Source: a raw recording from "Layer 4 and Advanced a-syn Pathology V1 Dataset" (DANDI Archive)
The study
Alpha-synuclein preformed fibrils, which seed Lewy-like aggregates, were injected into mouse primary visual cortex (V1), and neuronal calcium was imaged there in vivo. The collection follows layer 4 activity (Scnn1a-Cre:GCaMP8s mice, 3-6 months after injection) and advanced pathology (Thy1-jRGECO1a mice, 11-13 months).

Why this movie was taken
It is one of many runs, a spontaneous activity run 3 months after injection in a live Scnn1a-Cre:GCaMP8s mouse. The file does not say whether this mouse received fibrils or was a control. GCaMP8s, targeted mainly to layer 4 excitatory neurons, brightens when they fire; it does not label aggregates. Left: two-photon fluorescence, fixed contrast. Right: same field, dF/F above each pixel's 30th percentile in this clip, black 0% to white +58%; fine speckle is noise and embossed edges are tissue motion. The excerpt is raw frames 966-1565 of 3000, recorded at 10 Hz, four averaged per frame: 150 frames, 0.4 s apart, 0-59.6 s of clip time. Frames were rigidly aligned (largest shift 4 px), downsized and smoothed; bleaching was not corrected. Spatial scale is not recorded; the picture may be rotated or mirrored.

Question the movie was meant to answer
Without a stated visual stimulus, which cells, if any, change in fluorescence, when and where, and are any changes isolated or shared?

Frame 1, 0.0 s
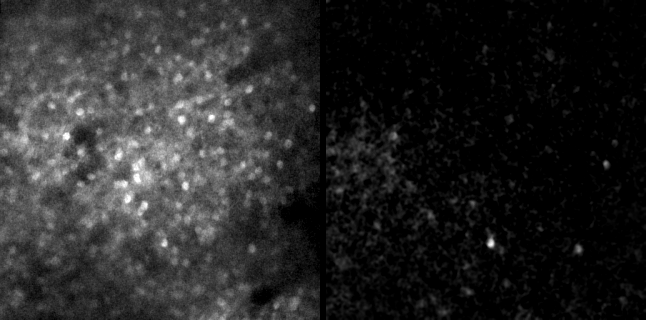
The tissue is layer 4 of mouse visual cortex, where excitatory neurons receive thalamic input and pass it on through dense local connections to one another and to other layers. When these neurons spike, calcium enters through voltage-gated channels and GCaMP8s brightens, rising fast and decaying over some hundreds of milliseconds, so 0.4 s frames report bursts better than single spikes. Many small GCaMP8s-bearing somata sit in a hazy neuropil of dendrites and axons, interrupted by dark gaps that are probably blood vessels or their shadows. Resting brightness also reflects expression level and focus, so the bright somata are not necessarily the active ones.

With no stated stimulus, the experiment asks whether ongoing activity arises in single cells or is shared; aggregates are not labelled, and this mouse's treatment is unknown.

The network is mostly quiet now. One soma is strongly above its baseline and two others, well separated from it, are moderately so, consistent with sparse, independent firing. A weaker, diffuse elevation fills the neuropil beside one of the dark gaps at the field's edge, with few distinct cells in it. It may be the local input or processes of a co-active group, although out-of-focus signal or slight axial motion could contribute.

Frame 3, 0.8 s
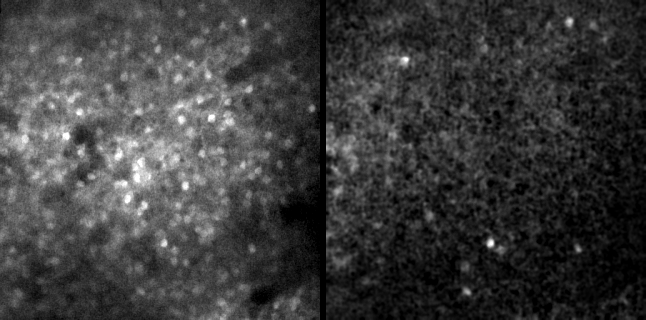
The network is moving from near quiet into a weak shared rise, with a few cells firing more strongly on top of it. GCaMP8s signal climbs in two steps across most of the neuropil, staying highest in the patch by the field's edge that was already elevated. A rise this broad probably reflects many dendrites and axons receiving common input, perhaps with a change in brain state. Few embossed edges argue against a lateral shift, but axial motion could still add to it.

Three widely separated somata brighten during this time: one near the upper edge is already up at 0.4 s, while the other two are faint then and clear by 0.8 s. They probably fired bursts under the same drive, though chance overlap is possible. The strongest soma from the start stays bright, which suggests continued spiking, since a single burst should have begun to decay. One of the two moderately active cells has faded into the background.

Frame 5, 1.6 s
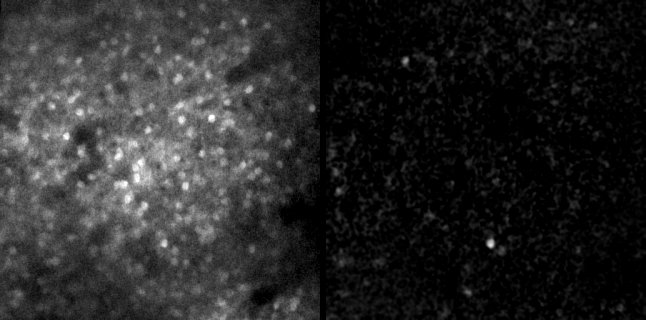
The weak shared rise has ended, and the network is returning to sparse firing. GCaMP8s signal falls through the neuropil by 1.2 s and is near baseline almost everywhere by 1.6 s. The patch by the field's edge fades too, leaving only a few faint, soma-sized spots. Common input to these dendrites and axons probably stopped, letting calcium be cleared and the indicator unbind over hundreds of milliseconds. Embossed texture at 1.2 s shows slight tissue motion, so a focus change remains a rival explanation for part of this field-wide rise and fall.

The cells do not all follow the neuropil. The somata near the upper edge and in the lower right fade to near background, as expected after brief bursts. Another in the upper left dims by 1.2 s but then holds, perhaps through a little further spiking. The strongest soma stays bright throughout, so its activity is probably sustained and largely independent of the shared event.

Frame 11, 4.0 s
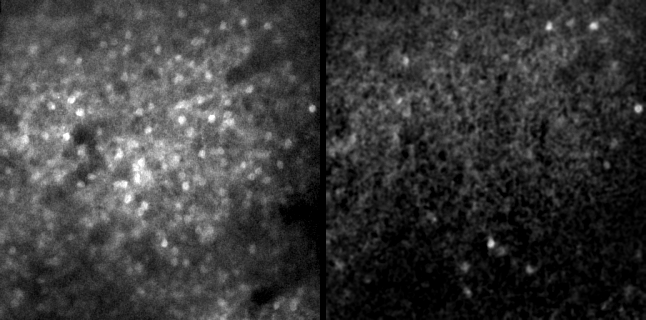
A second weak shared rise has followed the first within about two seconds, so the network seems to alternate between near quiet and broad, low-level activation. At 2.0 s almost only the persistent soma is clearly up. GCaMP8s then climbs through the neuropil by 2.8-3.2 s, more in the upper part of the field than the lower. Common input or a brain-state change probably drives it, but streaked texture at 2.8 and 3.6 s shows tissue motion, so the dip at 3.6 s may not be neural.

Individual cells join at different times. Of three neighbours near the upper edge, the middle one leads at 2.4 s, all three are up by 2.8 s, and the outer two remain strong at 4.0 s as the middle one fades, suggesting staggered bursts. The upper-left soma fades, then probably fires again at 3.2 s. A soma at the right edge appears by 3.6 s and is strong at 4.0 s. The persistent soma has dimmed a little but remains active.

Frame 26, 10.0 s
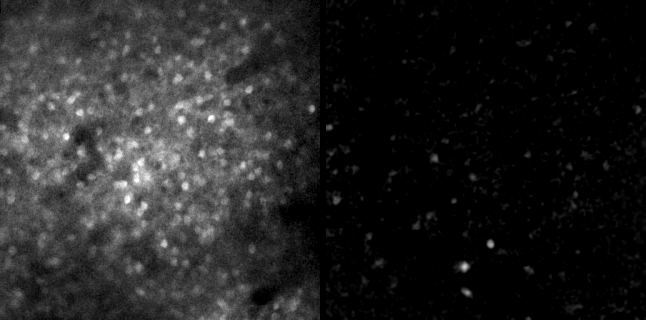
The second shared rise comes in pulses, recruits many cells, then collapses to near quiet. GCaMP8s in the neuropil peaks at 4.4 s, mainly in the upper field, sinks at 5.2 s, and climbs again by 6.0 s into the lower field too. Recruitment is greatest at 7.2 s, when about thirty scattered somata stand out together. The signal dips at 7.6 s, recovers mainly on the left, lifts across the whole field at 9.2 s, and is near baseline by 10.0 s. Shared input or a brain-state change probably raises excitability in waves, with recurrent layer 4 connections adding to it; slight tissue motion at 8.8 s probably adds texture.

Cells take part differently. An upper-left soma flares at 4.8 s and is faint by 6.0 s, like a brief burst. Two lower neighbours of the persistent soma, weakly active at 4.0 s, stay strong from 6.0 to 8.8 s and, with that now dimmer soma, outlast the event, which suggests repeated spiking. The dips fit the earlier idea of alternation, although the field does not fall fully quiet between pulses.

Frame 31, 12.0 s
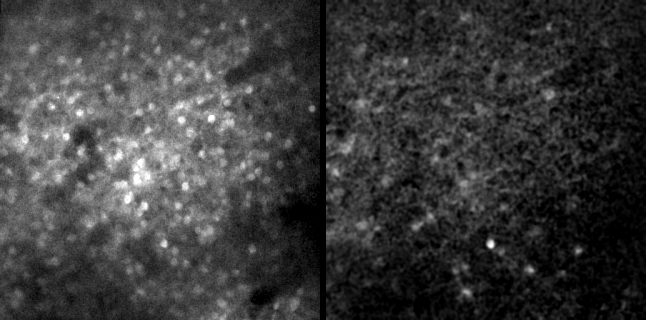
The network stays near quiet for about another second, then enters a third shared rise. Through 11.2 s GCaMP8s in the neuropil sits close to baseline. It steps up across much of the field by 11.6 s, first mainly in the upper and left parts, and strengthens by 12.0 s while the lower right lags. So abrupt an onset fits common input arriving across many dendrites and axons, probably through a network or brain-state change, though a small focus shift could add to it.

The persistent soma, still active through the lull, brightens again as the rise begins, so it probably fires more under shared drive as well as on its own. Its two lower neighbours now diverge: the nearer fades to near background, while the farther one dims by 11.2 s and then recovers. Two lower-right somata become clearer from 11.6 s, and several along the left edge join by 12.0 s. A soma near the upper edge is bright only at 11.6 s, like a brief burst.

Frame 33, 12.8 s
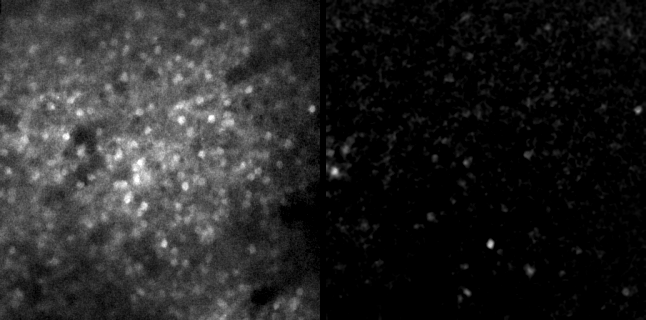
The third shared rise collapses after about a second, leaving a few cells active on their own. GCaMP8s fades first from the lower neuropil at 12.4 s, then across almost the whole field by 12.8 s. Withdrawal of common input or a brain-state change probably ended it. About three quarters of the excess fluorescence goes within one 0.4 s step. The indicator alone could follow that: in fly visual neurons jGCaMP8s halves in about 0.2 s (PMC10060165). Resting somata keep nearly the same sharpness, so a focus shift is not needed to explain the fall.

Some cells start up as the network falls silent. A left-edge soma, faint at 12.0 s, climbs through 12.4 and 12.8 s; the right-edge soma that fired near 4 s also returns at 12.4 s and stays up. Their opposite direction suggests late bursts. The persistent soma remains bright, supporting largely independent spiking. Of the two lower-right somata, one is near background by 12.4 s and the other only dims, while the persistent soma's farther neighbour also weakens.

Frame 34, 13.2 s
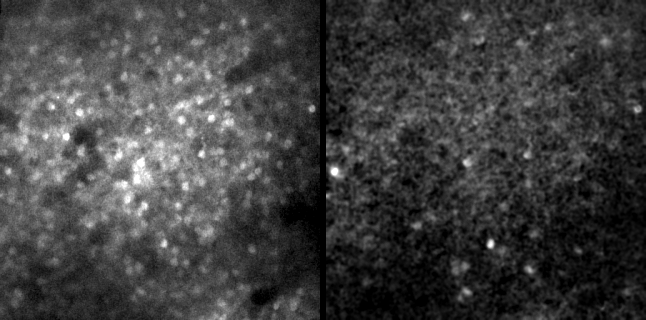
The network lifts again only about 0.4 s after going quiet, as a broad, weak rise in GCaMP8s through the neuropil, stronger in the upper field than in the lower right. Renewed common input to dendrites and axons, or a brain-state change, probably drives it. The fall at 12.8 s may therefore have been a pause in the third event rather than its end. The dark gap in the left half stays low, so the rise follows labelled tissue. Resting somata stay as sharp as in the lull and the neuropil shows no clear embossing, so tissue motion or a focus change is not needed to explain so sudden a change, though neither is excluded. Movement of the animal could bring arousal, but its behaviour is not shown.

Few cells join strongly. The left-edge soma brightens further and a central soma, faint at 12.8 s, becomes clear, suggesting added spiking. The persistent soma stays bright, still independent of the neuropil's swings. The right-edge soma also stays up and looks ring-shaped, as expected of cytosolic indicator excluded from the nucleus.

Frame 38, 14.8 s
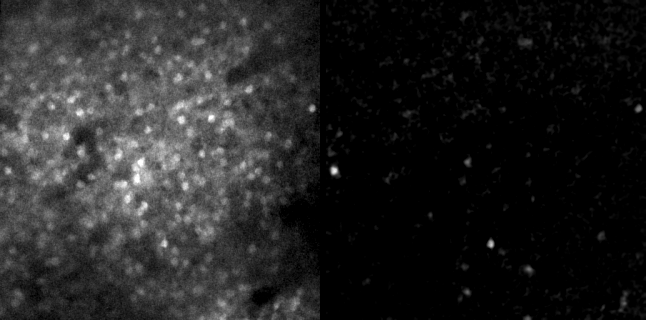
The network's renewed rise lasts about a second and then collapses region by region, back to near quiet with a few active cells. GCaMP8s stays raised through most of the neuropil at 13.6 s, falls first in the lower right by 14.0 s, lingers in the upper left at 14.4 s, and is near baseline by 14.8 s. Common input probably weakened earlier in some parts of the tissue than in others, followed by calcium clearance. Streaked texture at 13.6 and 14.0 s shows tissue motion, so a tilt or focus change could mimic part of this gradient.

The central soma peaks at 13.6 s and fades over the next second, like a burst riding on the shared rise. The right-edge soma stays compact and bright at 13.6 s, which supports real activity there; it then weakens but is visible again at 14.8 s. The left-edge and persistent somata outlast the collapse, only slightly dimmer, which suggests spiking that does not depend on the shared drive.

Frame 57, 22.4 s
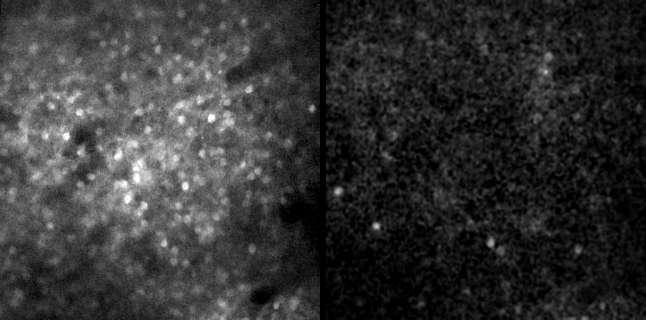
The network drops to its deepest quiet so far, then shows weak, partial rises with a largely new set of cells active. GCaMP8s in the neuropil is at baseline at 16.0 s and again at 18.0 s; texture at 16.8-17.2 s is mostly tissue motion. At 18.4 s the neuropil rises mildly in one step, most in the right-centre, where one soma is strong and a neighbour is ring-shaped, as expected of cytosolic indicator excluded from the nucleus. By 20.0 s this signal remains only in the lower right. A second weak rise begins in the upper left at 21.6 s and is broad by 22.4 s, with two adjacent somata up in the upper right. Common input probably drives these rises, though focus could contribute.

A lower-left soma switches on at 19.2 s as the first rise fades and stays bright to 22.4 s, suggesting repeated spiking. The left-edge soma fades and a cell below it becomes active. The persistent soma also sinks to background by 17.6 s and returns at 21.6 s, without its two lower neighbours. So I should correct "persistent": it fires in long bouts with pauses.

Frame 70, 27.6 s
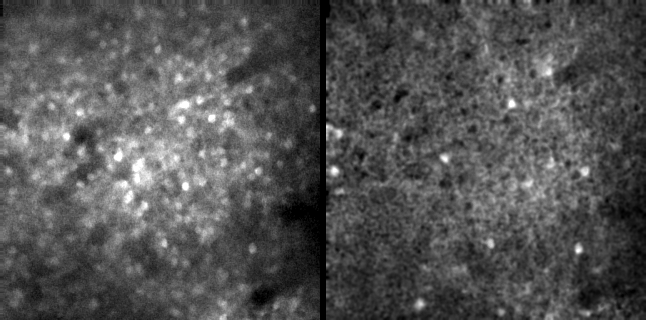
The network stays at a low, uneven level for about three seconds, then enters a broad shared rise. From 22.8 to 26.0 s, GCaMP8s in the neuropil is weak and mostly toward the upper left, with one modest field-wide lift at 24.4 s. It climbs across most of the field at 26.8 s and further at 27.6 s, probably because common input or a brain-state change reaches many dendrites and axons. Resting somata blur by about 5% at 26.8-27.2 s but are sharp again at 27.6 s, when the rise is larger, so blur cannot explain most of it. Soma-sized dark spots within the rise probably include cells that did not join.

Some cells fire before the neuropil rises. A left-edge soma, probably the one active near 13 s, returns at 24.0 s and is strong by 24.4 s, one of the upper-right pair keeps firing, and an upper-centre soma is strong by 26.0 s. The long-bout soma stays bright through the lull and nearly holds its total signal as the field lifts around it, so it does not clearly join. A left-central soma is strong by 26.8 s and several right and lower somata by 27.6 s, suggesting staggered recruitment. The lower-left soma has faded, ending its bout.

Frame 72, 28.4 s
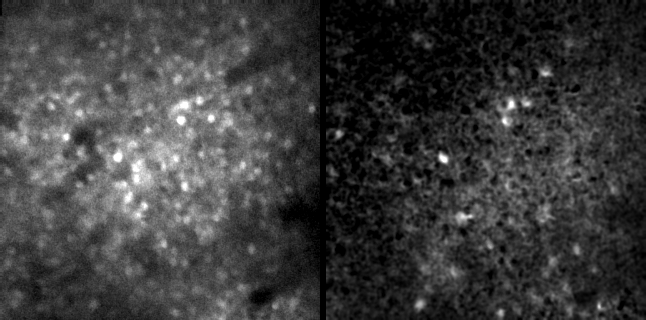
The broad rise holds until 28.0 s and then falls by half within one 0.4 s step, leaving several strongly active somata and a glow in the centre and lower right. GCaMP8s in the neuropil falls most in the upper left at 28.4 s. Common input may have weakened in some regions before others. However, resting somata are blurriest at 28.4 s, so motion or defocus in this frame may exaggerate the fall and its dark, soma-sized holes.

A local group stands out as the wider network dims. One upper-right-of-centre soma has been strong since before the rise. Its neighbour on one side was already active by 27.2 s and merely holds its signal, so it becomes clear because the surroundings fall. The neighbour below brightens at 28.0 s, while the neuropil is steady, and again at 28.4 s, which suggests a real burst. They may share local input or recurrent excitation, though one pass cannot show that they are connected. The left-central soma also stays bright, so it is probably still firing. The left-edge and right-hand somata fade, as after brief bursts, while a lower-central soma's new signal follows dark-light edges and may be partly motion.

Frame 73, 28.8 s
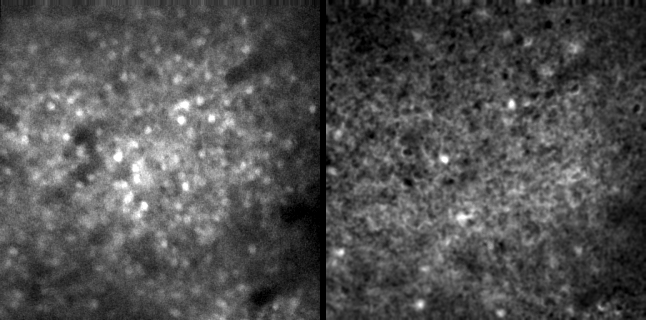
The network is broadly raised again within 0.4 s of its fall, with GCaMP8s up through most of the neuropil, including the upper left, which had just been near baseline. It is strongest in a band across the middle of the field, more toward the lower half. Resting somata also regain their sharpness in this frame, so the fall at 28.4 s was probably only a dip, deepened by blur, within one longer event. Continued or renewed common input to dendrites and axons is the likelier driver of this lift, although a small tissue shift leaves some doubt about its size.

The local trio begins to break up: one cell remains bright while its two neighbours lose part of their signal and stand out far less against the raised neuropil, consistent with bursts that are ending. A soma low on the left edge switches on, also brightening in the raw fluorescence, so it probably fired. The left-central soma stays strong. The lower-central soma keeps its signal despite the new shift, making real activity there more likely than I suggested.

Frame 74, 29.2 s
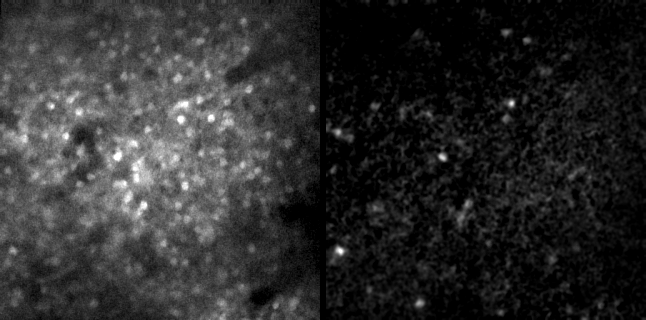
The network is back near quiet, with a few somata still active over neuropil close to baseline. GCaMP8s falls across almost the whole field within one 0.4 s step, leaving only a faint glow in the centre-right. Common input has probably ended, with calcium clearing and the fast indicator unbinding within the step. Resting somata are about as sharp as they were in the raised frame at 28.8 s, so a focus change is a poor explanation for that lift or for this fall.

Several cells keep their signal through the collapse, so their activity is probably real and local. The left-central soma and the remaining bright member of the trio dim only a little, while the other two members are now weak. The low left-edge soma stays strong, and a bottom-edge soma persists more weakly. A mid-left-edge soma stands out more clearly, perhaps with a small burst. The lower-central signal shrinks to two faint spots, which weakens my case for strong firing there.

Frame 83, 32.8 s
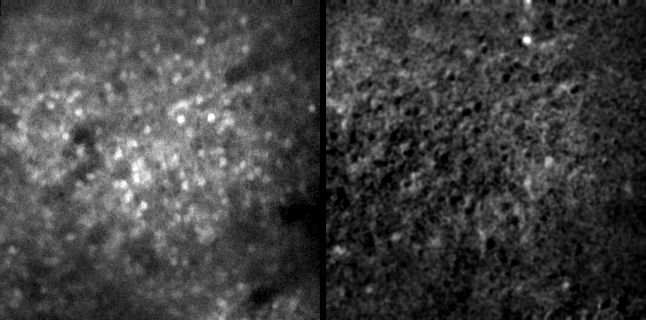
The network settles into about two seconds of near quiet, then a broad rise begins, with tissue motion making its size uncertain. GCaMP8s in the neuropil is close to baseline from 29.6 to 31.6 s, with only a faint glow toward the right. It lifts weakly across the field at 32.0 s, while resting somata are nearly as sharp as usual, so renewed common input is plausible at that point. They blur by about 7% at 32.4 s and have largely recovered at 32.8 s, when the rise is much stronger, so blur alone does not make it. Dark holes with bright crescents at 32.8 s do show that the tissue moved.

Single cells follow their own timing. The left-central soma and the last bright trio member both fade from 29.6 s, ending their bouts. The low left-edge soma holds until 32.0 s, suggesting repeated spiking. A soma near the right edge appears by 31.2 s, and an upper-edge soma, faint then, is strong by 32.0 s and stays compact through the motion, so it probably fired.

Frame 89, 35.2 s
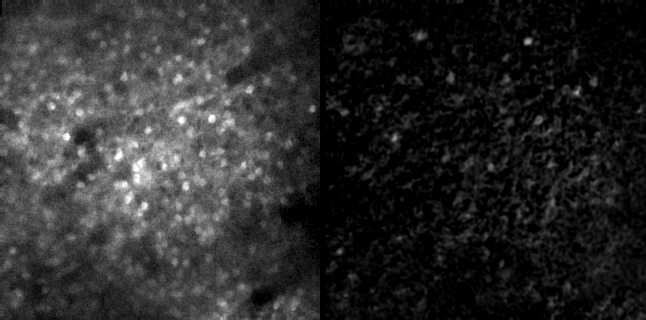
The network stays broadly raised for about two seconds with one sharp dip, then returns to near quiet. GCaMP8s in the neuropil falls at 33.2 s except toward the upper left, rebounds at 33.6 s mainly in the upper field, and stays up until 34.8 s as it spreads more evenly. Resting somata are blurred at 33.2-33.6 s, with motion texture at 33.6 s, so motion or focus may shape the dip and rebound. They then sharpen while the neuropil is still raised, and are at their sharpest at 34.8 s. Common input to dendrites and axons therefore probably sustains the later part, and its withdrawal is a better explanation than focus for the field-wide drop at 35.2 s, when sharpness barely changes.

The upper-edge soma peaks around 33.2 s and declines gradually to 35.2 s, unlike the neuropil, which supports a real bout of spiking that wanes. An upper-left soma and one beside the left dark gap stand out weakly after the collapse, perhaps from small bursts.

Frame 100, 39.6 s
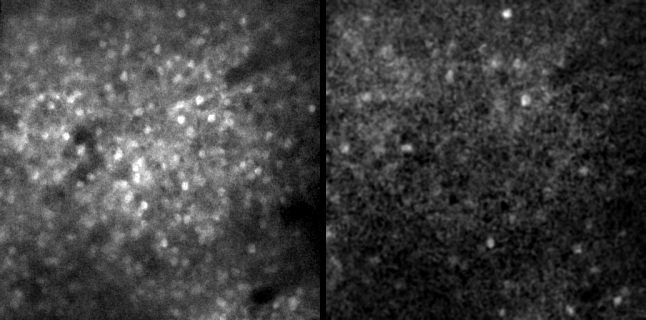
The network stays near quiet apart from a brief lift, then enters a shared rise across the whole field. GCaMP8s in the neuropil is low at 36.0 s, rises weakly everywhere at 36.4 s in a blurred, embossed frame, and drains away by 37.2 s, lingering longest in the upper left. The main rise follows: all parts of the field climb together at 37.6 s and again at 38.0 s, most strongly in the upper left. So wide an onset favours common input to many dendrites and axons. Resting somata stay sharp from 38.0 to 39.6 s, so focus is unlikely to explain it.

Somata take turns within the rise. A left-edge cell, one bordering the left dark gap and one above them are clear by 38.0-38.8 s and mostly weaker by 39.6 s, so they probably burst under shared drive. An upper-central soma, faintly active even in the lull, peaks around 38.8 s. By 39.6 s cells near the upper edge and right of centre brighten, and the long-bout soma in the lower centre returns after about ten seconds of silence. The earlier upper-edge soma fades out after 36.8 s.

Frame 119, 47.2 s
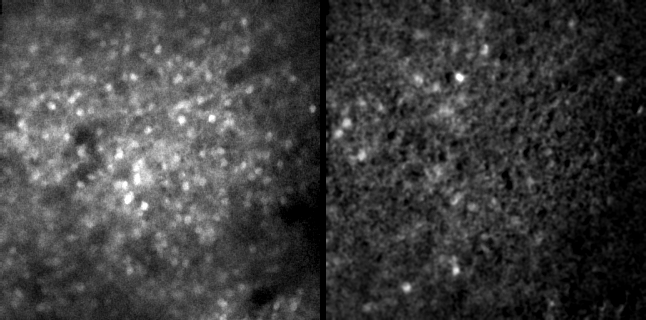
The network does not settle after the build-up: shared activity lasts until about 46.4 s while different cells take turns. GCaMP8s in the neuropil rises in pulses, at 40.8, 42.0, 44.0 and 46.0 s, usually strongest in the upper left. After the last it collapses at 46.8 s and partly returns by 47.2 s. Changing common input probably drives the pulses: resting somata stay sharp at their peaks, although motion texture from 43.2 s adds some doubt.

The somata give firmer evidence. The right-of-centre cell weakens at 40.4 s, recovers by 42.0 s, dims at 42.8-43.2 s and is strong again at 44.0-44.4 s, suggesting repeated bursts. The long-bout soma in the lower centre persists through 44.4 s and is gone by 46.0 s. An upper-left soma builds from faint at 40.8 s to very bright at 44.8 s, as with repeated spiking, while a small lower group turns over beside one continuing cell. The gap-bordering soma peaks near 44.0 s and is gone by 46.0 s. An upper-central soma strengthens from 46.0 s, and three cells near the left edge are active together from 46.4 s, possibly sharing local input.

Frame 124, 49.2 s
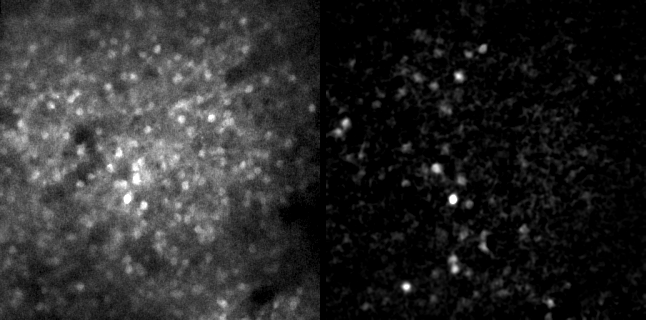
The network falls into deep quiet between its cells while scattered neurons keep firing. GCaMP8s drops through the neuropil at 48.0 s, rebounds mainly across the left and centre at 48.4 s, then falls over two steps almost to baseline at 49.2 s. Fading common input, followed by calcium clearance, could explain the final decline, but the single-step dip and rebound probably include focus or tissue motion.

A central soma gives the clearest new event: it appears at 47.6 s, holds through the dip, then becomes very bright from 48.4 s, as repeated spiking would produce. Of two weaker cells that appear beside it, one largely fades by 48.4 s and the other stays faint. A soma just above joins at 48.8 s and outlasts the neuropil, suggesting a late burst. The upper-central soma, the left-edge pair and the lower cells also persist, whereas the third left-edge cell fades, so their shared bout has split. A crescent-shaped lower-central signal may be partly motion.

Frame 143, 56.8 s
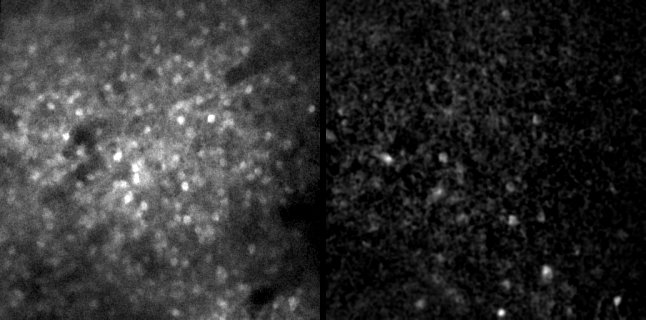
The cells that kept firing at 49.2 s end their bouts, the network falls almost silent, and a different few then start up amid weak, local rises. A neighbour of the upper-central soma brightens from 49.6 s and peaks at 50.0 s, probably a burst, before GCaMP8s rises weakly through the neuropil at 50.4-50.8 s; the left-edge pair fades. At 51.2 s neuropil and most somata drop together. The central soma alone stays strong, so its spiking probably outlasted the shared input, but it wanes by 52.8 s and is faint by 54.4 s. The field's lowest levels do not sink progressively through the clip, so bleaching is unlikely to explain this low.

The neuropil lifts at 52.8-53.6 s, mainly in the lower and right tissue, goes quiet at 54.4 s and lifts again at 54.8 s. A bottom-edge soma comes up with the first lift and stays on through the lull; with one in the lower right it is strong by 55.2 s. Local common input may recruit them, and they then outlast it. By 56.8 s a weak rise covers mainly the upper and left tissue, and a lower-right corner soma has joined. The stretched signal beside the left dark gap may be partly motion.

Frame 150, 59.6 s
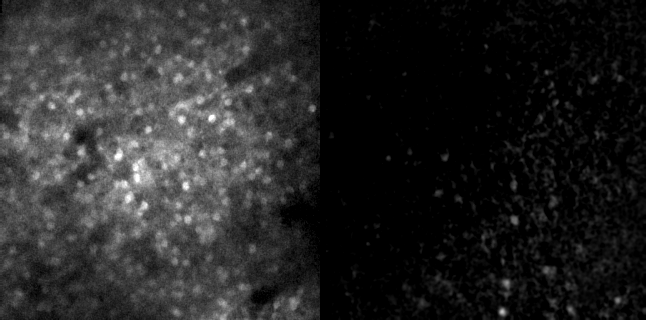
The network ends the clip nearly silent, after two more weak lifts that do not last. GCaMP8s in the neuropil collapses at 57.6 s, returns faintly at 58.4 s, spreads most broadly at 58.8 s and drops by 59.2 s. Brief common input is likely: resting somata do not change in sharpness as the signal comes and goes, and soma-sized dark spots at 58.8 s may simply be cells that did not join. At 59.6 s the upper left is darkest, and the faint lower-right signal is streaked, as tissue motion would make it.

Individual cells change more slowly. The bottom-edge soma stays strong through 59.2 s, suggesting repeated spiking, then weakens; the lower-right and corner somata wane. A right-of-centre soma strengthens at 58.8-59.2 s and fades, probably a late burst, while one just above the bottom-edge cell emerges by 58.8 s and persists. The signal beside the left dark gap stays compact and in place as it fades, so real activity is likelier there than I suggested.

